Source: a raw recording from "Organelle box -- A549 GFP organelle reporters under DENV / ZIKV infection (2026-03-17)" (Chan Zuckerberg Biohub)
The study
Live A549 human lung adenocarcinoma cells, each well carrying one GFP-tagged marker (NPM1, H2BC21, ACTB, SLC3A2 or G3BP1), were imaged in 3D every 6 h on a spinning-disk confocal in two uninfected wells, one Dengue-infected well and one Zika-infected well. The collection allows markers to be compared across these conditions.

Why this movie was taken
It is one of 9 Zika fields with this marker (well D5); it was not selected for what it shows and may be uneventful. Left panel: GFP-tagged G3BP1, described by the caption as a stress granule marker, as a maximum projection that may not span the cells' whole depth (gamma 0.7, fixed contrast, brightest parts can saturate). Right panel: label-free phase, one plane, same field. Five frames, at 0, 6, 12, 18 and 24 h after the first; filming began a few hours after virus was added, exact delay and dose not given. 0.353 µm per pixel. No channel reports which cells are infected. Cells can move, divide or detach unseen between frames; bleaching, drift and focus are uncorrected. Fields of one well may overlap and are not independent replicates.

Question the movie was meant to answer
Over 24 h in a Zika-exposed well, does the level or distribution of G3BP1-GFP, or the shape or number of the cells, change, and if so when and in which cells?

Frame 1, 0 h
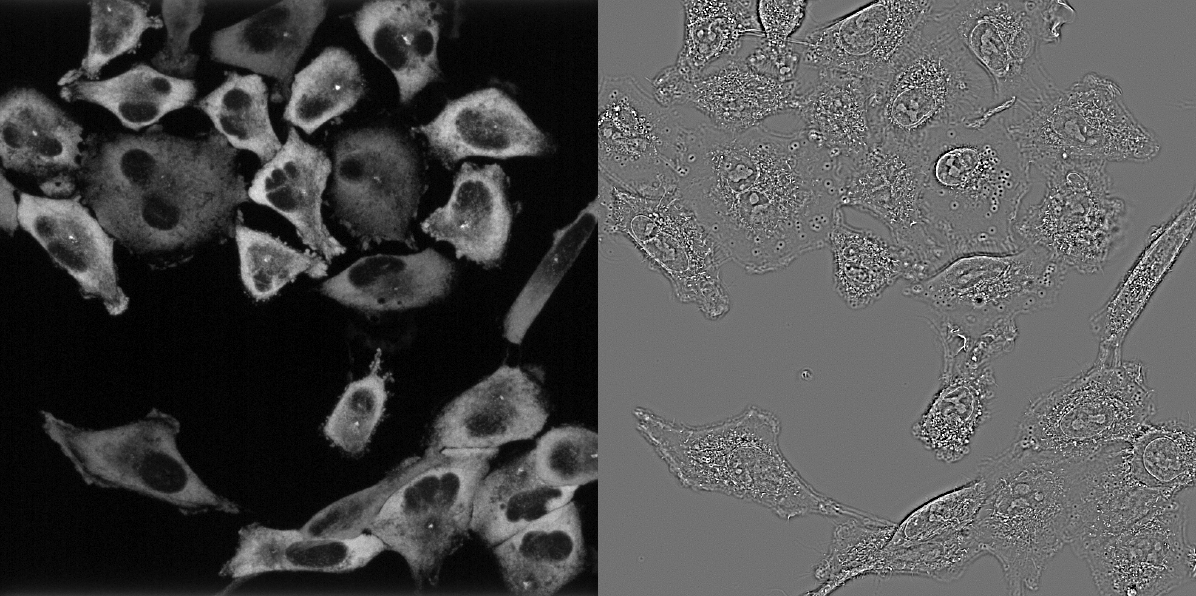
These A549 cells hold G3BP1 mostly dispersed through the cytoplasm, as unstressed cells normally do. G3BP1 binds RNA. When stress blocks translation initiation, often through eIF2α phosphorylation, mRNAs leave ribosomes and G3BP1 condenses with them into stress granules. Zika's RNA genome is translated and copied on ER membranes, and its double-stranded intermediates can activate PKR and trigger that pathway. In other work, however, Zika restrains granule assembly and its capsid binds G3BP1 (PMC6613768), so a smooth cytoplasm would not show that a cell is uninfected. The experiment asks whether exposure changes G3BP1 or cell survival.

A few hours after virus addition, G3BP1-GFP fills the cytoplasm and is largely excluded from nuclei. Many cells carry one or a few small bright puncta, often near the nucleus, rather than the many scattered granules of a full stress response. Cells in the uninfected wells carry the same puncta, so these belong to the reporter line: small G3BP1 assemblies, aggregated fusion protein or autofluorescent lysosomes.

The population is already mixed: two broad, flat cells, one with two nuclei, look dimmer, partly perhaps because they are thin, and many others have lobed, notched or paired nuclei, as this line also shows without virus. Most cells are spread and attached with ruffled edges, and open substrate remains, so there is no widespread cell death yet.

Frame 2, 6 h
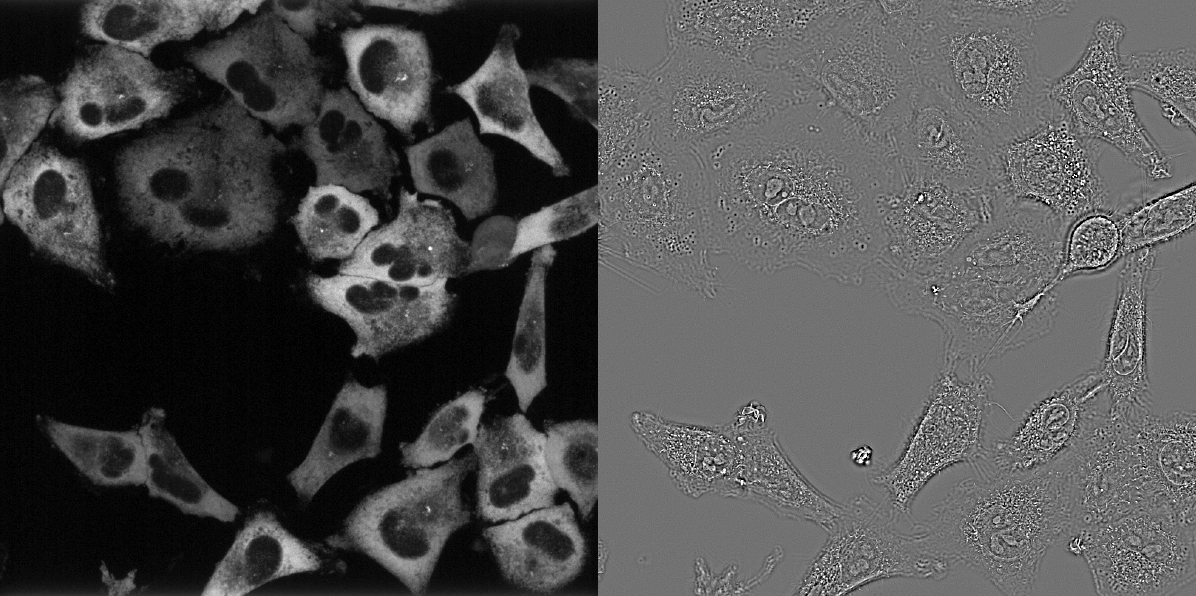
The cells keep G3BP1 dispersed and go on moving and probably dividing, so no field-wide stress-granule response has developed. G3BP1-GFP still fills the cytoplasm around dark nuclei, with only the same few perinuclear puncta. Their persistence without multiplying fits stable aggregates or lysosomes better than growing granules, though granules could form and dissolve within six hours.

The isolated spread cell has probably divided: two smaller, similarly bright cells now share its place. Near the centre, two abutting cells both have multilobed nuclei. They may be daughters of the lobed-nucleus cell seen earlier, passing on a chromosome-segregation defect, but cells moved too far to trace this. Such nuclei were present at the start and are common in cancer lines, so they are not evidence of Zika.

One cell has rounded up, with dim G3BP1 and no clear nuclear exclusion; it could be entering mitosis, dying or partly outside the projection. A few clumps of debris suggest limited death, while most cells remain spread.

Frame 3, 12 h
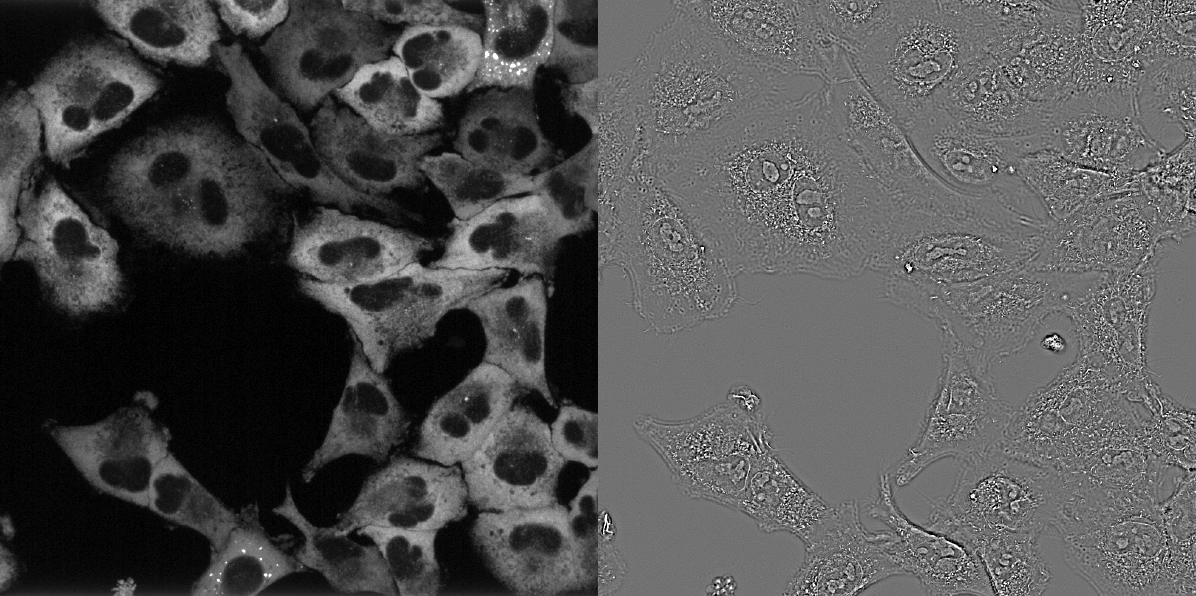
Two cells now appear to have assembled stress granules, while their neighbours keep G3BP1 dispersed. One at the upper edge holds many bright G3BP1-GFP puncta of varied size in the cytoplasm beside its nucleus, and one at the lower edge holds about a dozen around its nucleus, unlike the one or few puncta seen elsewhere. No cell in three fields from the uninfected wells, filmed on the same schedule, has such clusters, so ageing of the culture or imaging alone is an unlikely cause. Such a cell-by-cell response would fit viral double-stranded RNA activating PKR in a minority, with Zika restraining assembly in others; ER stress acting through PERK could do the same, and infection is unmarked.

Many nuclei look indented or lobed, several cupping a patch where G3BP1 is dimmer or grainier. In other work, Zika gathers remodelled ER into a juxtanuclear replication zone that dents the nucleus into a bean shape (PMC8699624). Such nuclei and patches are about as common in the uninfected wells, however, so by themselves they do not mark infection here.

Faint specks have also gathered between the nuclei of the large binucleate cell and between the nuclear lobes of a dim neighbour of the upper-edge cell; these are far weaker than the granules.

Cells have packed more closely on one side, probably by division and migration. The rounded cell is no longer identifiable, so its fate is unknown; there is no widespread loss.

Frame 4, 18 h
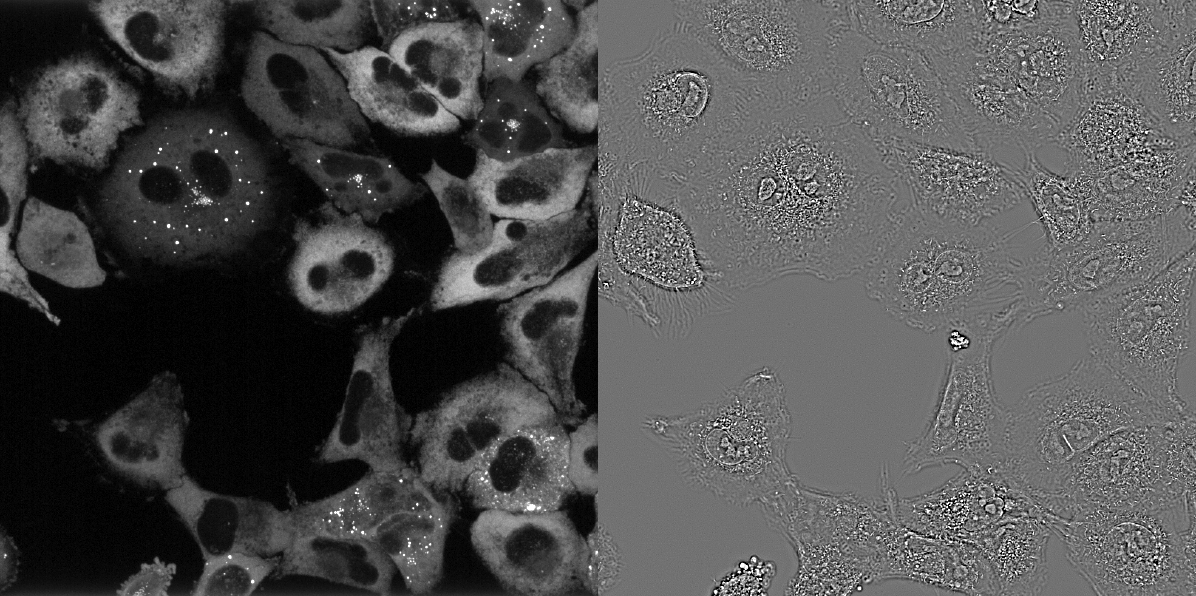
Stress-granule assembly has spread from two cells to about eight, while most neighbours still keep G3BP1 dispersed. The large binucleate cell, nearly granule-free at 12 h, now holds about thirty round G3BP1-GFP puncta in its cytoplasm and a cluster between its nuclei, where it had only faint specks before. Its diffuse signal has fallen only about 10% while its total, granules included, is nearly unchanged, so existing G3BP1 has condensed rather than been made or lost. Several cells near the lower edge carry many irregular granules. The lower-edge cell that already had granules at 12 h shows fewer, though it is now cut by the field edge, so granules may have dissolved or lie out of view.

Two dim cells instead show a tight juxtanuclear cluster and a few outlying puncta; one had only faint specks between its nuclear lobes at 12 h. Granules may be gathering there along microtubules, or G3BP1 may be collecting beside a viral replication zone, which in Zika-infected A549 cells clusters at the microtubule-organising centre (PMC13288479).

The staggered onset fits viral RNA crossing a PKR threshold at different times, with Zika's restraint incomplete. In other work, eIF2α phosphorylation in Zika-infected A549 cells also rises only after 12 h and depends largely on PKR (PMC10653888). Infection remains unmarked. Granule-bearing cells remain attached. One smooth cell on the left has contracted, leaving retraction fibres; G3BP1 now fills it with no nuclear shadow except faint dark patches, as expected once the nuclear envelope breaks down around condensed chromosomes, so it is probably in mitosis.

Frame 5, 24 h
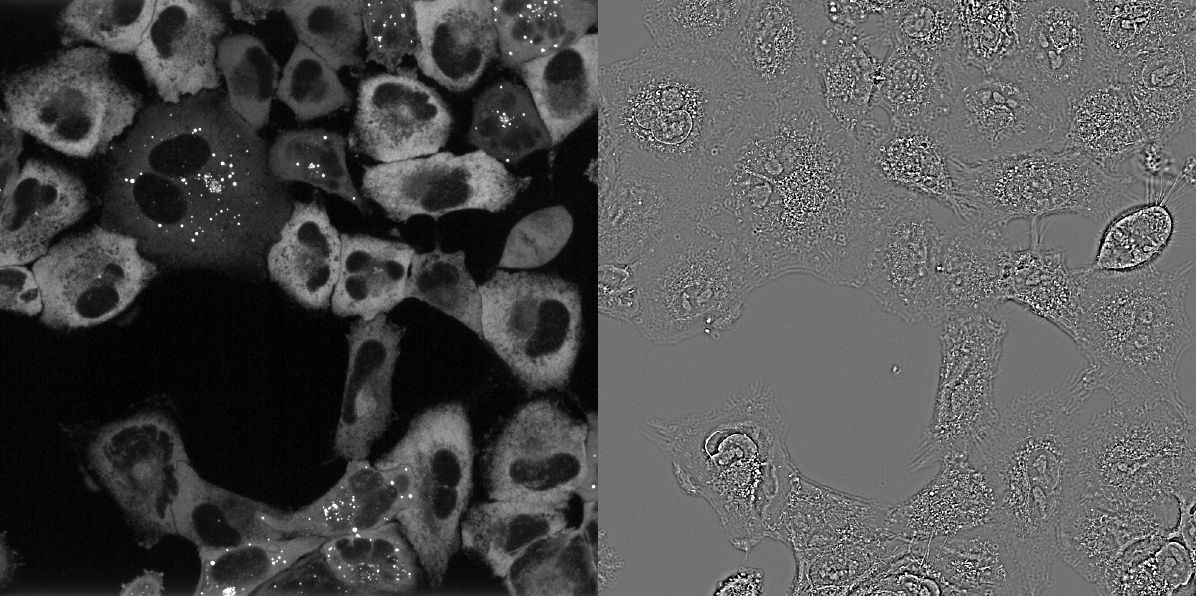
The stress-granule response has levelled off in this field: about eight cells carry many granules, as at 18 h, while most keep G3BP1 dispersed. The binucleate cell retains its granules and has spread further; its diffuse signal has fallen about 20% since 12 h, but its total has not, so G3BP1 is thinning out and condensing rather than disappearing. More than four-fifths of its puncta now lie to one side of its nuclei, partly because the nuclei have moved the opposite way. In one dim cell, the fine juxtanuclear specks have become fewer, larger puncta, as expected if granules fuse; partial disassembly is also possible. The lower-edge cell that had shown fewer granules at 18 h has many again, including a dense cluster, so its granules either reformed or came back into view. Lasting granules suggest sustained or repeated stress. The granule-rich cell near the lower right cannot be traced, so its granules may have dissolved or it may have moved.

Several smooth cells now have a nucleus curved around a dim cytoplasmic zone with a diffuse, G3BP1-brighter core. The extreme case, on the lower left, has its nucleus bent around a large zone, with ring-like structures in phase, where at 18 h it had a compact lobed nucleus. In other work, Zika packs the ER into a ring-shaped compartment around the microtubule-organising centre and dents the nucleus (PMC8699624). That would fit, but curved nuclei also occur in the uninfected wells and nothing here labels the ER or virus, so only the lower-left cell looks clearly unusual.

Division probably continues: a rounded cell shows G3BP1 throughout except a faint midline band, resembling a metaphase plate. The contracted cell at 18 h probably divided too, as spread cells occupy its place. There is no widespread loss.

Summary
G3BP1 is an RNA-binding protein that stays dispersed while mRNAs are translated and condenses with them when initiation stalls, as when viral double-stranded RNA activates PKR. At 0 and 6 h, A549 cells held G3BP1-GFP smoothly in the cytoplasm, with a few small puncta that uninfected cells also carry. By 12 h two cells had formed many bright puncta, probably stress granules; by 18 h about eight had, including the large binucleate cell, and at 24 h the number was about the same. In the binucleate cell, total G3BP1-GFP stayed nearly constant while its diffuse part thinned, so the protein condensed and redistributed; granules and nuclei then moved apart. Most cells kept G3BP1 dispersed. Lobed nuclei were common from the start and are as common without virus, though one smooth cell ended with a nucleus strikingly bent around a juxtanuclear zone. The field grew more crowded, through probable division and migration, without widespread loss. Two other fields of the same Zika well also formed granules from 12 h, while three fields from two uninfected wells formed none in 24 h. Staggered onset fits cells crossing a stress threshold at different times, with Zika possibly suppressing granules elsewhere, but which cells are infected is unknown.

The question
Largely answered for distribution. G3BP1-GFP changes in a minority of cells: puncta multiply in two cells at 12 h and in about eight at 18 and 24 h, compared with the smooth 0 and 6 h frames. The binucleate cell gives the clearest same-cell evidence, being almost free of granules at 12 h and full of them at 18 h. Its diffuse signal falls about 20% by 24 h, but its total does not, and the cell spreads, so this is not a loss of protein; uninfected fields do not dim, so bleaching is not the main reason. Because the uninfected wells show no granule-rich cell at any time, the granules go with Zika exposure. With one Zika well and no infection marker, direct infection cannot be separated from signals passing between cells. Nuclear shape does not differ overall from uninfected wells; the lower-left cell at 24 h is the exception. Visible cells rise from about 26 to about 36, with no widespread death. Cell-covered area grows from about 50% to 64% but hardly after 12 h, whereas in the uninfected fields it gains 27 to 39 percentage points over that time. Slowed growth is possible, but fields started at different densities.

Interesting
1. Granules often appear in cells that already had dim G3BP1, notably the binucleate cell, dim from 0 h. Reporter level, cell size or ploidy might affect the stress threshold. Low confidence, since bright cells also respond and thin cells look dim. Test: track cells and relate early volume-corrected signal and DNA content to granule onset.

2. At 24 h the cells whose nuclei curve around a dim zone with a brighter core lack granules, while several granule-rich cells have nuclei split into many lobes. Zika's ring-shaped replication compartment looks similar (PMC8699624), so cells with established compartments may suppress assembly. In other work, only about 40% of phospho-eIF2α-positive cells in Zika cultures stained for viral envelope (PMC10653888). The separation is suggestive; the cause is a guess. Test: stain for double-stranded RNA, Zika envelope and phospho-eIF2α, then challenge smooth cells with arsenite, against uninfected controls.

3. Granules cluster beside or between nuclei where faint specks were already visible at 12 h in two cells. That site is probably the microtubule-organising centre, where Zika replication vesicles also gather in A549 cells (PMC13288479), so transport and local assembly are both possible. The clustering is clear, the mechanism unknown. Test: image every few minutes with ER and microtubule markers, then add nocodazole.

